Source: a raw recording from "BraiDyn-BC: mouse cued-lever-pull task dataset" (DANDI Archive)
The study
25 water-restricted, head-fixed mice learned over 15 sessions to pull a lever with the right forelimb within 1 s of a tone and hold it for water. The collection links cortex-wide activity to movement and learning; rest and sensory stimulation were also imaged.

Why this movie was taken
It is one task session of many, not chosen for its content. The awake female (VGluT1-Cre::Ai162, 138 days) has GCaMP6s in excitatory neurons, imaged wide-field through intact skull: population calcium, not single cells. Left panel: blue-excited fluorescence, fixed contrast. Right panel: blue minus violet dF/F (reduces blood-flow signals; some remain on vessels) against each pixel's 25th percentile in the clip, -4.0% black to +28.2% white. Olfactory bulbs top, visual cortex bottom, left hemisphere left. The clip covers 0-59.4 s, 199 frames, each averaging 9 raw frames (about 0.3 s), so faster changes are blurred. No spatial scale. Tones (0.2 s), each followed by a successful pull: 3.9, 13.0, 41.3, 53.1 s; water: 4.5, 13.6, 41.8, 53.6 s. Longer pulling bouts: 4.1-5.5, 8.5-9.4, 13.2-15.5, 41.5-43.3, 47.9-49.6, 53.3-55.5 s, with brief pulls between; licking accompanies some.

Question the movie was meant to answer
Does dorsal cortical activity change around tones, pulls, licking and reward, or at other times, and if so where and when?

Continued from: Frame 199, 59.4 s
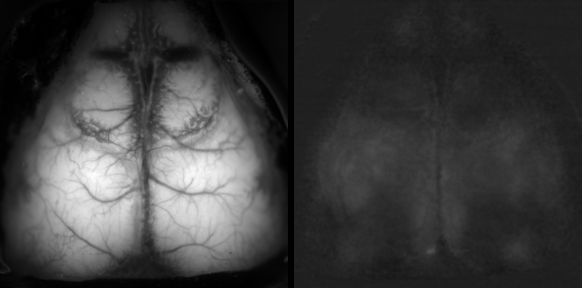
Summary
Dorsal cortex behaves as several partly independent networks that switch on and off within about a second, and much of this follows the mouse's own movements: cortex-wide activity tracks body movement on the load sensor (correlation 0.85 over 2 s blocks). In all four cued pulls (from 3.9, 13.0, 41.3 and 53.1 s), anterolateral frontal cortex rises early on both sides around a relatively dim medial frontal core. Parietal limb and trunk cortex then strengthens and often outlasts it, probably reflecting sensory feedback. Activity drains within a second or two of bout end, broadly in keeping with GCaMP6s decay after spiking drops. The olfactory bulbs often peak late, perhaps with sniffing.

Uncued pulls also recruit somatosensory cortex, both long ones (8.5, 33.8 and 47.9 s) and brief ones (near 0, 17.8, 22.5 and 57.2 s). The frontal crescent and the sinus glow are strong when the mouse licks and nearly absent in the one long pull without licks (47.9 s). Other patterns appear in relative stillness: medial frontal, retrosplenial and higher visual cortex at 38.7 s, and a visual burst at 39.9 s that has largely fallen by 40.5 s. Quiet periods (deepest at 2.7, 12.9 and 25.8 s) are brief.

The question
Largely answered for where and when, less for cause. Frontal cortex rises at 4.2, 13.2-13.5 and 41.7 s, as pulling and licking begin, and at 52.8 s, before the fourth tone; parietal cortex is strong at 5.4, 14.7, 42.3-43.5 and 54.0-55.8 s. Similar activation without tone or water (9.9, 34.2 s) shows that neither is required. Licking and pulling separate in part: anterolateral frontal cortex averages 5-12% in the long bouts with licks and under 1% in the pull without, where probable forelimb cortex is instead left-dominant (13% against 7%). Only one long pull lacked licks, frontal foci also appeared without a lick at 28.5 s, and the link recurred in one other day-5 mouse but was weak on this mouse's day 1. Activity as strong or stronger occurs away from trials, including the largest cortex-wide event (19.2 s, with vigorous body movement) and the 39.9 s burst. Tone and water cannot be separated from movement in four trials at 0.3 s resolution, and sinus glow makes signals during licking less certain. No learning effect can be judged from one session.

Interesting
1. The 39.9 s visual burst is confined mostly to both visual cortices and comes while the body is nearly still. Similar bursts recur in this mouse's pre-training rest and day-1 recordings. It could be a response to light or an eye movement, strong spontaneous activity, or an abnormal synchronous discharge, as reported in some GCaMP6 lines, although those events usually spared or only weakly involved visual cortex [PMC5604087]. The burst is certain, its cause is not. Native-rate traces, eye video and cortical field potentials, compared with mice in which expression is delayed, would separate these.

2. Visual cortex is often one-sided (right at 33.0 s, left at 47.1 s), and activity can ring a dark V1 (38.7, 39.6 s). This suggests lateralised input or higher visual activity independent of V1. I am fairly confident of the asymmetry, less of the area borders. Retinotopic mapping and tracking of both eyes would test it.

3. The bilateral frontal crescent may be mainly tongue and jaw motor cortex, which lies laterally in the frontal lobe [PMC6859494], hiding a left-sided forelimb signal in rewarded pulls. I am moderately sure. Comparing all pulls with and without licks across the session, with licking and body movement regressed out, would test it.

